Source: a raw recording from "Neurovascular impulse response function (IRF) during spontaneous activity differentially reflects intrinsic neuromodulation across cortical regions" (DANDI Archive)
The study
The authors image the dorsal cortex of awake, head-fixed mice at rest and ask whether the coupling between neuronal activity and blood changes depends on neuromodulators (norepinephrine, acetylcholine). Pupil, whisking and body movement track arousal.

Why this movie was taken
It is one of many spontaneous-activity recordings, not chosen for its content. Male Thy1-jRGECO1a mouse, no stimulus, window over one hemisphere, anterior up (picture may be rotated or mirrored). Edges of an implanted electrode array may show. Left: neuronal calcium (jRGECO1a). Middle: acetylcholine (GRAB-ACh). Right: total haemoglobin (dilating vessels brighten). Each pixel shows change from its clip median; brighter is more. Ranges: calcium -8.0 to +10.1% dF/F, GRAB -14.8 to +25.3% dF/F, haemoglobin -2.0 to +2.1 uM. Clip 0-54 s, 181 frames, 0.3 s apart; GRAB and haemoglobin have every second frame interpolated. Single cells are not resolved. Fluorescence was corrected for haemoglobin absorption, but vessel artefacts, motion and bleaching may remain. Pupil stays at 29-34% of eye diameter; the accelerometer rises at 10-12, 32-40 and 52-54 s, with more whisking. No spatial scale.

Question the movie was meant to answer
How do calcium, acetylcholine and blood volume vary over the cortex at rest, and how do they relate to each other and to arousal?

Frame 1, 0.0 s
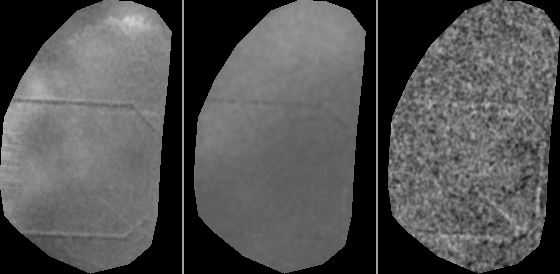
The dorsal cortex of this awake mouse couples three processes. Pyramidal neurons, the main cells labelled in Thy1-jRGECO1a mice, admit calcium when they fire, so each pixel sums many cell bodies and their neuropil. Axons from the basal forebrain release acetylcholine, which binds the GRAB-ACh sensor on cell membranes and, in other work, rises with whisking and movement. Active neurons, astrocytes and interneurons signal to arteriolar smooth muscle; dilation then raises total haemoglobin, typically one to two seconds after the neurons fire. Acetylcholine and norepinephrine can act on both neurons and vessels, so the recording asks whether this coupling shifts with arousal.

At the start, the animal is in a quiet state by the accelerometer, and the cortex is near its own median. Calcium is raised in a compact patch at the anterior end, probably frontal motor cortex, and more weakly along the presumably lateral margin, suggesting local rather than global firing. Acetylcholine is modestly higher over anterior and lateral cortex than posteriorly, a smooth gradient that could reflect regional cholinergic tone, or partly bleaching this early in the clip. Haemoglobin shows no organised regional change above noise, only faint vessel-like lines posteriorly, so no widespread dilation is evident.

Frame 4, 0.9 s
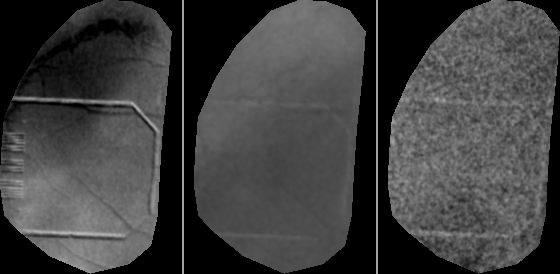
Calcium over the anterior half of the hemisphere falls well below its median between 0.3 and 0.9 s, deepest toward the anterior and lateral margin, while posterior cortex dips at 0.6 s and then partly recovers. Frontal pyramidal neurons may have paused together: when firing stops, calcium is pumped out, and jRGECO1a half-decays in roughly 110-180 ms in these mouse lines (PMC6181368), so the speed is plausible. However, vessel outlines darken and the array edges gain paired light and dark borders at the same time, so the brain has probably shifted slightly under the window. The fall therefore cannot be read as purely neuronal, least of all in the very dark vessel-like band at the anterior margin.

Acetylcholine keeps its smooth anterior-to-posterior gradient but falls everywhere, by roughly 2-4% dF/F, so cholinergic tone is waning rather than surging. Haemoglobin dips slightly across the whole hemisphere at 0.6 s, by about 0.3 uM. This coincides with the calcium fall, too early to be its ordinary vascular consequence and no larger than the resting fluctuation.

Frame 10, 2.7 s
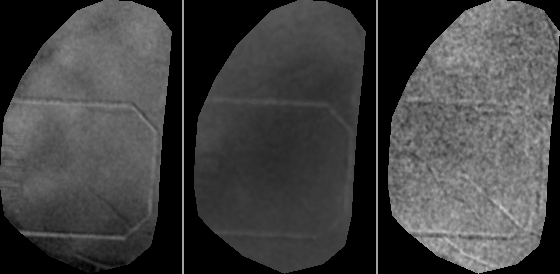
A compact group of frontal pyramidal neurons becomes active together in anterolateral cortex, probably secondary motor cortex. Its calcium emerges at 1.2 s while the surrounding cortex is still low, peaks at 1.5-1.8 s, dips at 2.1 s, returns at 2.4 s in the same place and is gone by 2.7 s. The fixed position and smooth outline, unlike a vessel or array edge, favour local synchronous firing, perhaps recurrent excitation alternating with inhibition or slow-wave-like down states; sampling at 0.3 s could miss or alias faster cycles. The lateral cortex joins only briefly at 1.5 s. This strengthens the neuronal reading of the earlier fall, although movement remains a contributor.

Acetylcholine keeps drifting downward across the hemisphere, with no burst matching the calcium, so a cholinergic surge is unlikely to drive it. Haemoglobin climbs back from its low at 0.6 s to about its median by 1.8 s, and rises slightly further by 2.4 s in posterior cortex and along posterior vessels. The recovery is broad and began before the frontal group peaked, so it is not a clear dilation to that firing.

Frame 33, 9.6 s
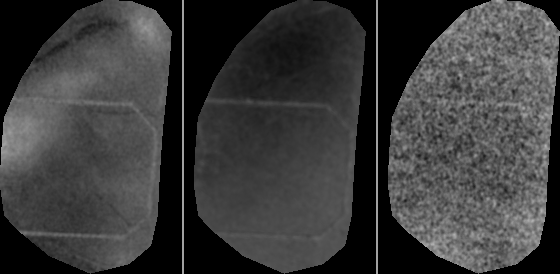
Pyramidal neurons now fire in separate regional groups rather than as one sheet. A lateral-central patch at 3.0 s gives way to lateral cortex at 3.3 s and posterior, probably visual, cortex at 3.6 s. A broad anterolateral rise at 5.1 s, with sharpened array edges that point to some movement, is followed at 5.7-6.0 s by a compact lateral patch, probably somatosensory cortex. At 7.2 s that patch is below its median while the frontal group is active; both are low at 8.4 s, and by 9.6 s lateral cortex is active again with a small anteromedial focus. Shifting thalamic or corticocortical drive could recruit these areas in turn, but these snapshots cannot establish propagation.

Acetylcholine rebounds by about 4% between 3.0 and 3.6 s, alongside the posterior calcium rise, then falls until about 7.2 s. It recovers posteriorly from 8.4 s while frontal cortex stays low, reversing the initial gradient. Bleaching cannot explain either recovery; cholinergic release, the later one regional, might.

Haemoglobin drifts slightly down, apart from a brief hemisphere-wide rise at 9.0 s, with no clear local dilation after the lateral burst. The posterior vessel lines fade by 3.9 s.

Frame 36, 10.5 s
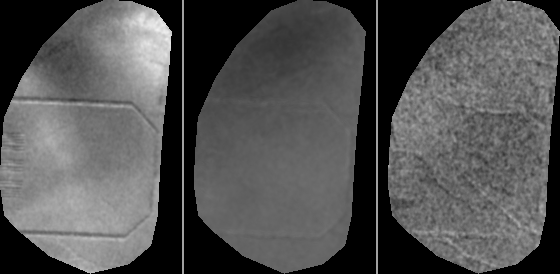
The cortex enters a more active, cholinergic state as the mouse starts to move, in step with the accelerometer rise at about 10 s. The lateral calcium patch is gone by 9.9 s, when anterolateral calcium is also low. Calcium climbs back toward its median at 10.2 s, and by 10.5 s pyramidal neurons are active most strongly in anteromedial frontal cortex, with weaker patches in lateral cortex, probably somatosensory, and posteriorly. Motor commands and sensory feedback from whiskers and body could recruit these areas together. Anterolateral cortex stays low, so the activation is not uniform. The array edges swap their paired borders, showing brain movement, but that would not easily produce such broad, smooth patches.

Acetylcholine rises across the whole hemisphere, including frontal cortex, as expected if basal forebrain axons fire together with arousal; in other mice their activity follows facial movement within 100-200 ms (PMC10238096). Because 10.5 s is an interpolated sample, the rise falls somewhere between 10.2 and 10.8 s, and I cannot say whether acetylcholine or calcium leads.

Haemoglobin shows sharper vessel lines, probably from movement, but no clear regional dilation; a vascular response would be expected later.

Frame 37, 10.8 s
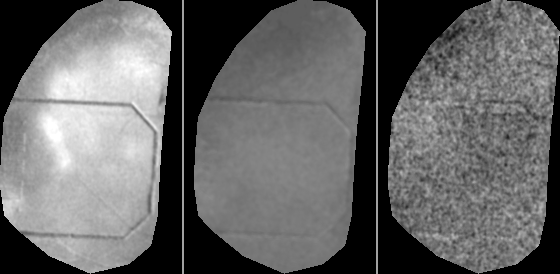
Pyramidal neurons across most of the hemisphere are now active together, and movement onset has recruited the areas that lagged. Within 0.3 s calcium climbs in the anterolateral cortex that was low at 10.5 s, and in an elongated lateral strip, probably barrel cortex, that brightens where only a weak patch stood before. Whisking would explain this, through sensory feedback from the whiskers and motor-to-sensory projections. The medial frontal focus persists but now lies further back, while the most anterior rim and far lateral margin stay lower. Frontomedial cortex therefore brightened before the lateral strip peaked, but two frames cannot show that one drove the other.

Acetylcholine rises further everywhere, still lowest anteriorly, and as a smooth sheet without the calcium hotspots. That fits diffuse cholinergic release, although GRAB-ACh also responds more slowly than local firing may change.

Haemoglobin shows no matching increase, as expected so early, and is slightly low anterolaterally. The array edges change again, so the brain is still moving.

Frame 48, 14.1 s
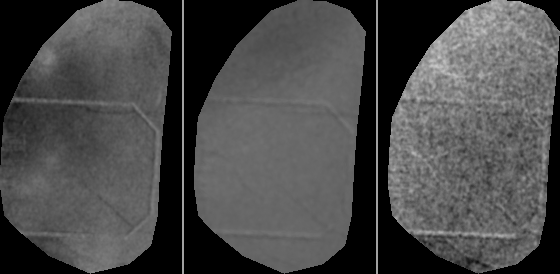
The vasculature now delivers the delayed response to the movement-onset activity. Total haemoglobin is raised by 11.4 s and strongest around 12.0 s, about 1.2-1.8 s after the calcium surge. Both tissue and branching surface vessels, probably arteries, brighten, which fits dilation better than displacement alone. The tissue signal falls first while the branches linger to 12.9 s. Blood volume then undershoots, and at 13.5 s is below its median posteriorly and laterally but not frontally, perhaps from noradrenergic constriction or passive recoil; it partly recovers by 14.1 s.

Calcium has largely subsided by 12.0 s, so dilation peaks after pyramidal firing has waned. Acetylcholine stays raised to about 12.0 s, then declines gradually, lowest frontally, through slower release, clearance or sensor unbinding.

Regional firing then resumes. At 12.6 s only the vessel-lined anterior rim is bright, probably partly artefact, while anterolateral tissue is low; that tissue becomes active at 12.9 s. A focus probably in somatosensory cortex appears with weaker frontal activity at 13.5 s and is gone by 14.1 s, when lateral cortex is low. Neither has yet produced a comparable dilation.

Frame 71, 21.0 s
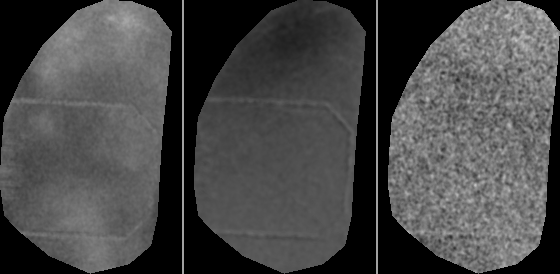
The mouse is back in a quiet state by the accelerometer, and pyramidal neurons keep firing in shifting regional groups. A compact anterolateral group, probably secondary motor cortex, is active at 15.3 s and again at 17.4 s, when anteromedial and lateral cortex are also raised; far-lateral cortex fires at 18.0 s. By 18.6 s calcium is low frontally but raised posteriorly; frontal cortex rebounds at 18.9-19.5 s, then falls again as lateral-central cortex, probably somatosensory, becomes active at 19.8-20.1 s, and recovers by 21.0 s. Alternating network states could explain this. Some displacement occurs at 18.6 and 19.8 s, but the frontal low persists at 20.1 s without it, so a real pause is likely.

Acetylcholine dips by 15.3 s and rises at 16.2-16.5 s, mainly outside frontal cortex and with slightly more whisking. It recovers a little posteriorly at 19.8 s, then falls by 21.0 s to its lowest frontal level so far in this interval. Simple clearance after movement cannot explain the rebounds; renewed cholinergic release without a body movement bout might.

Haemoglobin loses its front-to-back difference by 15.3 s, is lowest at 18.0 s and recovers by 19.8 s, perhaps slow vasomotion. No local dilation clearly matches a calcium patch.

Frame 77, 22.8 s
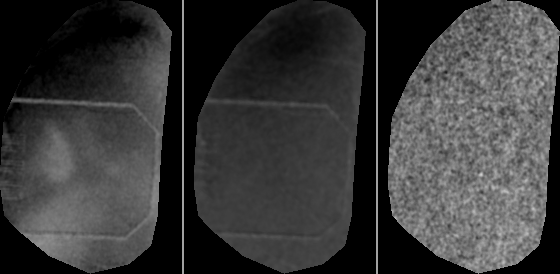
Pyramidal neurons switch between regional groups within 0.3-0.6 s, although the accelerometer reports no movement bout. An anterolateral group, probably secondary motor cortex, is active at 21.3 s. Calcium then surges over most of the hemisphere at 21.9 s, strongest in lateral cortex, probably somatosensory, and anteromedially. By 22.2 s lateral cortex is low, and a medial-central patch stands out at 22.5 s. At 22.8 s an elongated lateral strip, probably barrel cortex, stays active while frontal cortex falls to about 6% below its median. The strip lies close to the one seen at movement onset but its shape matches only loosely, so I cannot say the same neurons are recruited. Recurrent or thalamic excitation followed by a synchronous pause could explain this alternation. The array edges look brighter in such frames mainly because the tissue around them has dimmed; their paired borders shift little, so displacement is unlikely to explain the frontal low.

Acetylcholine drifts slightly lower, without a surge, so this widespread firing differs from the earlier cholinergic activation. Haemoglobin shows no regional dilation; a response to the 21.9 s burst would be expected later.

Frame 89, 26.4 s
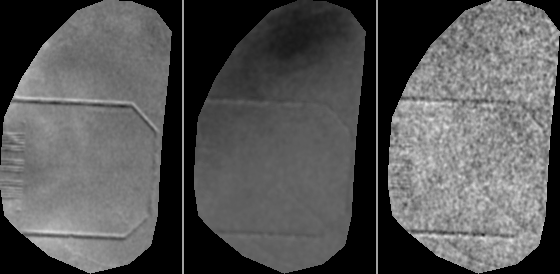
The cortex makes an abrupt cholinergic shift within this quiet period. Acetylcholine drifts down until 25.8 s, deepest frontally, then rises by about 6% dF/F across the hemisphere by 26.4 s, although frontal cortex stays lowest. Basal forebrain axons probably fired in a brief arousal without an accelerometer bout; sharper array edges suggest slight movement, which may contribute.

Before this, pyramidal firing shifts between regions. Frontal calcium recovers by 23.1-23.4 s while posterior cortex, probably including visual areas, becomes active, spreading posterolaterally at 24.0 s. By 24.6 s activity favours anterolateral cortex; far-lateral cortex follows at 25.2 s. At 26.1 s calcium rises over most of the hemisphere, strongest in posterior and lateral-central cortex, and is nearly even by 26.4 s. The cholinergic rise therefore accompanies a broad burst of firing, perhaps because one brief arousal drives both; the sampling cannot say which leads.

Haemoglobin is low laterally at 24.0 s, so the 21.9 s burst produced no obvious dilation. It rises broadly between 25.8 and 26.4 s, alongside acetylcholine. Dilation this soon after the 26.1 s burst would be fast, so movement or imperfect haemoglobin correction may contribute.

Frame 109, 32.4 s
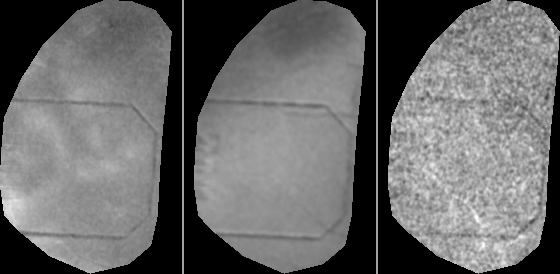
The cortex enters another aroused state as movement resumes. Acetylcholine starts to rise between 31.2 and 31.8 s, before calcium surges, and has gained about 10% dF/F by 32.4 s, alongside the accelerometer rise at about 32 s; basal forebrain axons probably fire together, although frontal cortex still lags. Earlier, acetylcholine falls only partly back by 28.2 s, rebounds at 29.4 s, above its 26.4 s level, and sinks again by 31.2 s without returning to the 25.8 s low.

Pyramidal firing favours anterior cortex at 27.3 s while posterior, probably visual, cortex is low. Anterolateral and medial-central patches follow at 28.5 s, frontal calcium is slightly low by 30.3 s, and posterior cortex recovers by 31.5 s. The movement-related activation begins at 32.1 s in the lateral strip, probably barrel cortex, medial-central patches and, most strongly, the posterolateral margin. Whisking could drive the strip, but frontal cortex stays weaker, unlike at 10.5 s.

Haemoglobin is low around 30.6 s and higher by 32.4 s, with bright posterior vessel lines. This is only about 0.3 s after the firing begins, early for a neurovascular response; arousal-linked drive, brain displacement or imperfect correction may contribute.

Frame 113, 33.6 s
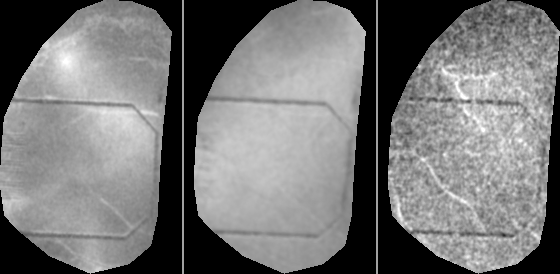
Movement has now recruited most of the hemisphere, including anterolateral cortex, which only lagged at 32.4 s. At 32.7 s calcium surges there, in the lateral strip (probably barrel cortex), in medial-central patches and at the posterolateral margin. These areas weaken from 33.0 s without returning to their median. By 33.6 s activity is strongest in a compact anterolateral focus, further forward than at 32.7 s, and a medial-central patch, while lateral cortex is only weakly raised. Whisking and motor drive could start the surge, and inhibition could then narrow it.

Acetylcholine keeps rising smoothly, including frontally, where it is no longer low relative to posterior cortex except at the anterior tip, consistent with sustained basal forebrain release or slow sensor unbinding.

Haemoglobin peaks in tissue and branching surface vessels at 33.0 s; by 33.6 s tissue, especially frontal, has fallen while the main branches linger, as after the first bout. The peak comes about 0.9 s after the regional firing began at 32.1 s, a plausible neurovascular delay, but too soon to be an ordinary response to the 32.7 s surge alone. Arousal-linked vascular drive may add to it, although bright vessel lines in the calcium signal indicate some displacement or imperfect correction.

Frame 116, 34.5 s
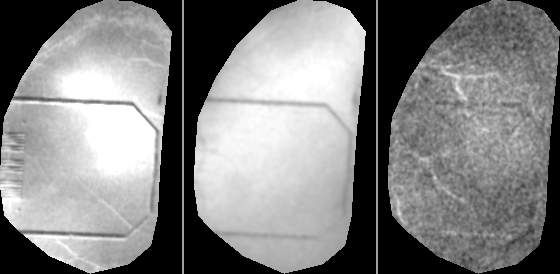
Sustained movement sets off a second, stronger burst in the pyramidal neurons. The compact anterolateral focus fades by 33.9 s, and at 34.2 s activity regroups further back in anterolateral cortex and in the medial-central patch, with the lateral strip reappearing in the pattern seen at movement onset. By 34.5 s the anterolateral and medial-central groups exceed the calcium range and nearly merge, while the anterior rim and lateral cortex respond less. Limb or trunk sensorimotor areas probably dominate, driven by motor output and body feedback. Paired borders at the array edges indicate displacement, but this would not easily make such smooth patches.

Acetylcholine keeps climbing everywhere, frontal cortex now included, so basal forebrain release probably continues through the lull between bursts.

Blood volume falls by 34.2 s, especially frontally and posteriorly, just when dilation to the 32.7 s surge would be expected. Only medial-central cortex stays relatively higher, perhaps a local response to its earlier firing amid noradrenergic constriction or recoil. The vessel lines fade and partly return, probably with movement.

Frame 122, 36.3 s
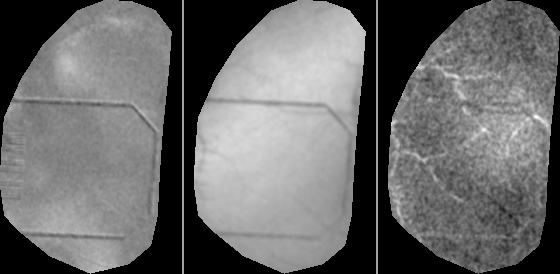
The medial-central cortex now dilates its vessels where its pyramidal neurons fired hardest, the clearest local match between calcium and blood volume so far. The burst merges with its anterolateral part by 34.8 s, then collapses within 0.3-0.6 s although movement continues, probably as inhibition ends it. Haemoglobin rises between 34.8 and 35.4 s in medial-central tissue and the branching vessels, probably arteries, converging there. It is strongest around 35.4-36.0 s, about a second after the burst, at nearly 1 uM against 0.1 uM or less in frontal and posterior tissue, and partly fades by 36.3 s. The earlier surge may have contributed. Anterolateral cortex responds less despite strong firing, so coupling seems regionally uneven, although its burst was also somewhat weaker.

Acetylcholine peaks around 34.8 s, at about 20% dF/F on average, then declines while staying raised. It is now weakest in posterior cortex rather than frontally, where the signal reaches the top of its range. Release probably wanes before movement ends; dark vessel lines suggest dilation absorption exaggerates the fall slightly.

By 35.7 s only a small anterolateral group, probably secondary motor cortex, remains distinctly active; it persists at 36.3 s, with weaker posterior activity.

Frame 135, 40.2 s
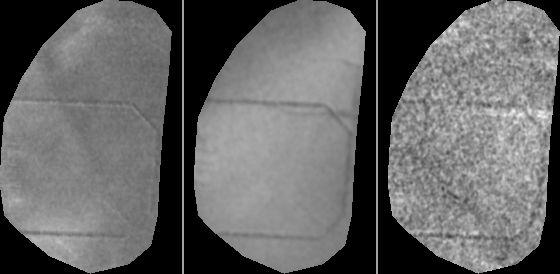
The cortex is losing cholinergic tone before the accelerometer bout ends at about 40 s. Acetylcholine holds at a plateau around 37.2-37.8 s, slips, rebounds slightly at 39.0 s, and at 40.2 s is still roughly 8% above its median, lowest frontally. Basal forebrain release therefore probably wanes while movement continues, with sensor unbinding slowing the decline.

Calcium dips over the whole hemisphere at 36.6 s with some displacement; at 36.9 s anterior cortex has recovered while posterior cortex stays low, perhaps a pause in visual cortex. By 37.5 s pyramidal neurons fire in small groups at the back of anterolateral cortex and the posterolateral margin. Calcium rises broadly at 39.0 s, a compact central patch, probably somatosensory or parietal, appears at 39.6 s, and activity is nearly even by 40.2 s. Continued movement no longer recruits a large burst, suggesting adaptation or inhibition.

The medial-central dilation has gone by 36.6-36.9 s. Haemoglobin then rises almost equally everywhere, peaking at 37.8 s near 1.4 uM, the largest tissue rise so far, without bright branches or a preceding broad burst. Capillary or venous refilling is possible, but so uniform and brief a change may also be a body-wide pressure or optical effect. It drops by 39.0 s and partly returns at 39.6 s.

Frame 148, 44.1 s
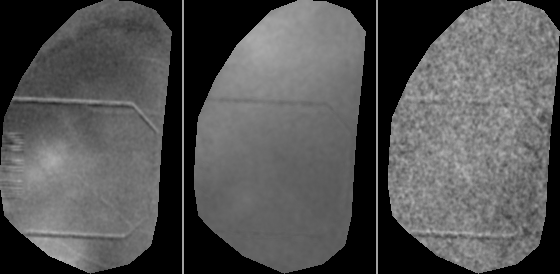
The cortical vessels appear to constrict as movement ends, then swing into dilation. Total haemoglobin falls from 40.8 s to a deep, hemisphere-wide low at 41.4 s, with the surface branches darkest. By 42.6-42.9 s blood volume is well above its median and a main diagonal branch, probably an artery, has turned from dark to bright; most of this fades by 44.1 s. Tissue and branches change together, the branches more, which favours real vasomotion over displacement. Noradrenergic constriction is a plausible guess for the low.

Pyramidal neurons fire in anterolateral and lateral cortex, probably secondary motor and somatosensory, at 40.8-41.4 s, during the constriction. The dilation follows by about 1.5 s, a plausible neurovascular delay, but it is far broader than the firing, suggesting arousal-linked drive too. Lateral cortex is low by 42.0 s while the posterior margin is active; a lateral-central focus appears at 43.8-44.1 s.

Acetylcholine dips at 41.4 s, then rises everywhere to a peak near 42.6 s, with somewhat raised whisking but little body movement. The rise is largest in frontal cortex, which afterwards stays high while posterior cortex declines. Regional cholinergic release could explain this reversed gradient.

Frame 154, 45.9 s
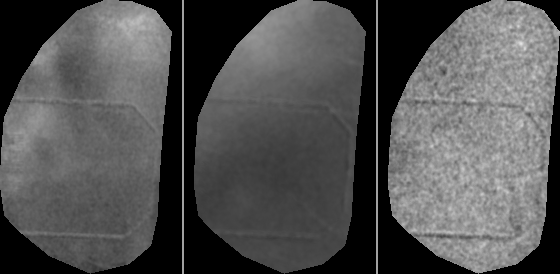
The quiet cortex drifts into lower cholinergic tone while its pyramidal neurons keep switching between regional groups. Acetylcholine declines smoothly, deepest in central and posterior cortex and least in frontal cortex, preserving the reversed gradient. This suggests basal forebrain release wanes regionally, although rising blood volume could exaggerate the fall if absorption correction is imperfect.

Calcium moves from the lateral-central focus to the lateral margin at 44.4 s, then anteromedial frontal, lateral and posterolateral cortex at 44.7 s. Frontal cortex is low by 45.0 s, when a medial-central focus appears; a compact lateral-central group follows at 45.3 s. Posterior, probably visual, cortex is active at 45.6 s but low by 45.9 s, as anteromedial and lateral areas recover. Corticocortical or thalamic alternation is plausible; the array edges shift little during the frontal lows at 45.0 and 45.6 s, so these are probably real pauses, although the dark vessel band along the rim adds to them.

Haemoglobin rises broadly from a low at 44.4 s to 45.6-45.9 s, about a second after the widespread firing. Delayed dilation is possible, but its lack of regional pattern also fits slow vasomotion.

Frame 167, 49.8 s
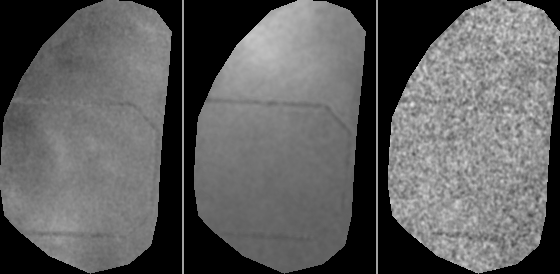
The quiet cortex regains cholinergic tone before the next accelerometer bout. Acetylcholine reaches its low in central and posterior cortex at 46.8 s, jumps by about 7% dF/F by 47.4 s, slides back until 49.2 s, then rises by about 6% across the hemisphere by 49.8 s. Frontal cortex stays highest, so the reversed gradient persists; brief pulses of basal forebrain release with regional differences are likely.

Pyramidal firing keeps switching between regions. Posterior-margin calcium is raised at 46.5 s while lateral cortex is low, then calcium rises over most of the hemisphere at 47.1 s, most posteriorly. A compact anterolateral focus, probably secondary motor cortex, appears at 48.0 s and broadens by 48.6 s. At 49.2 s anterior and lateral cortex are deeply low; the array edges shift little, so this is probably a synchronous pause. Posterior cortex rebounds at 49.5 s, and calcium is nearly even by 49.8 s, except for low far-lateral cortex. Both cholinergic jumps bracket a broad, posterior-weighted calcium rise, at 47.1 and 49.5 s, so a brief arousal may drive both.

Haemoglobin changes little, with a shallow low at 46.8 s and a small rise by 48.6 s without a local match to firing, favouring slow vasomotion.

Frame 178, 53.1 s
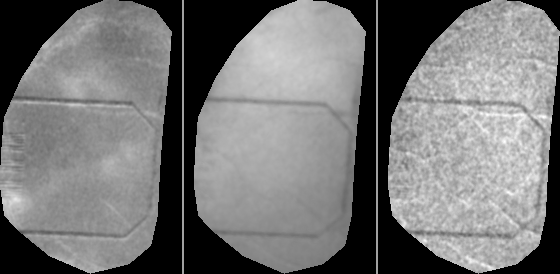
The cortex enters its third aroused state as movement begins near 52 s. Acetylcholine slips to a low at 51.6 s, though it keeps most of its 49.8 s gain, then rises everywhere by 52.2 s and further by 53.1 s. Lateral and central cortex partly catch up, but frontal cortex stays highest; basal forebrain axons probably fire together again.

Before movement, pyramidal firing alternates: lateral cortex is active at 50.4 s while anterolateral cortex is low, and by 51.6 s this has reversed. At 52.2-52.5 s discrete groups fire at the back of anterolateral cortex, in the medial-central patch and at the posterolateral margin, much as in the previous bout and probably partly sensorimotor. Lateral cortex is weaker. The burst is smaller than the previous bout's, dies down at 52.8 s and partly returns by 53.1 s.

Haemoglobin is slightly low frontally at 50.4-51.0 s, then rises broadly to about 0.9 uM by 52.8-53.1 s, with bright branches. At about 0.6 s after the foci appear, this suggests fast or arousal-linked dilation, although brain displacement probably sharpens the vessel lines.

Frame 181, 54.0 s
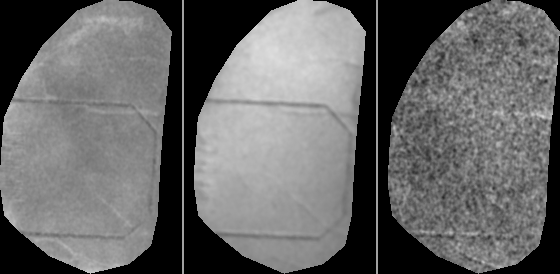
Movement triggers a second, broader pyramidal burst about a second after the first. At 53.4 s calcium surges at the back of anterolateral cortex, in the medial-central patch and across posterior cortex to its lateral margin, while lateral-central cortex responds less. These resemble the earlier movement-bout groups, with probable visual cortex added as the strongest. By 53.7 s the anterolateral focus stands out most clearly, and by 54.0 s calcium is nearly even, perhaps through inhibition.

Acetylcholine rises until 53.4 s, then levels off at about 12% dF/F above its median, still highest frontally. It thus outlasts the burst, consistent with continued basal forebrain release or slow sensor unbinding.

Blood volume collapses between the measured samples at 53.4 and 54.0 s, most laterally and least medially. Noradrenergic constriction or recoil could contribute, as similar falls occurred in earlier bouts, but this drop is fast and the array edges gain paired borders at 53.7 s, so displacement or imperfect correction may enlarge it. The clip ends before a normal delayed dilation to this burst could appear.

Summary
Pyramidal firing admits calcium, basal forebrain axons release acetylcholine, and vessels change diameter in response to neural and arousal signals. At rest, small groups of pyramidal neurons, often in anterolateral and lateral cortex, fired and fell silent within 0.3-0.6 s, as at 1.5-2.7 and 21.3-22.8 s. Each movement bout recruited broader calcium bursts (10.5-11.1, 32.1-33.0 and 34.2-35.1, 52.2 and 53.4 s), which ended within about a second or two, probably through inhibition. Acetylcholine rose as a smooth sheet with each bout, by roughly 12, 25 and 10% dF/F, and outlasted the bursts, but waned from about 35 s while the second bout continued. It also jumped without an accelerometer bout, as at 26.4, 47.4 and 49.8 s. Blood volume rose at 12.0 s, after the first burst, at 33.0 s, and medially at 35.4-36.0 s, after the strongest burst. It undershot at 13.2-13.8 and 34.2 s, rose almost uniformly at 37.8 s, and fell hemisphere-wide at 41.4 s as movement ended, then rebounded at 42.6 s. Dilation and constriction probably dominate, but some uniform swings could be optical or body-wide.

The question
Partly answered. Calcium is fast and regional, acetylcholine slower and smooth, and blood volume broad and noisy. Acetylcholine and calcium both rise with movement, and in the second bout acetylcholine starts to rise slightly before the main calcium surge. At rest they are weakly linked: the 21.9 s burst has no acetylcholine surge, but the jumps at 26.4, 47.4 and 49.8 s each coincide with a broad, posterior-weighted calcium rise. Cholinergic axons in other mice follow whisking as well as locomotion (PMC10238096), so small face movements could drive both. Dilation follows firing by about 1 s at 12.0, 33.0 and 35.4 s, most consistently in medial-central cortex. At rest the link is weak, many bursts lack a local response, and haemoglobin also changes early (32.4 s) or without matching firing (37.8 s). The frontal calcium lows are mostly not displacement artefacts, since the shifts visible at the array edges barely predict them. Three bouts, interpolated samples and unmeasured norepinephrine prevent any conclusion that neuromodulators change the coupling.

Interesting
1. The acetylcholine gradient reverses: frontal cortex is relatively low from about 8.4 to 33 s, overtakes posterior cortex at the peak of the second bout, when posterior cortex is weakest, and is highest from 42 s to the end. Part of this is that frontal acetylcholine swings more widely, as it also does in another recording of this mouse, but the gradient differs before and after the bout even at similar overall tone. Separate basal forebrain groups may set regional tone. I am fairly sure of the pattern, less of the cause. Test with a ligand-insensitive GRAB control and imaging of cholinergic axons.

2. After the 34.5 s burst, medial-central cortex dilates within about a second, while anterolateral cortex, which fired strongly though somewhat less, responds weakly. Coupling may differ by region through vessel supply or noradrenergic constriction. Confidence is low to moderate, from one event. Test by averaging many bursts, with local optogenetic drive and adrenergic blockade.

3. Similar medial-central and posterolateral groups recur at 32.1-32.7 and 52.2-53.4 s. A lateral strip pattern recurs at 10.8, 32.1-32.7 and 34.2 s during movement, and more faintly at 43.2 and 49.8 s without a clear accelerometer bout; a compact anterolateral focus recurs both at rest and during movement. They may be sensorimotor modules also reached by internal drive. Confidence is moderate. Test by mapping whisker and limb responses, then trimming the whiskers.

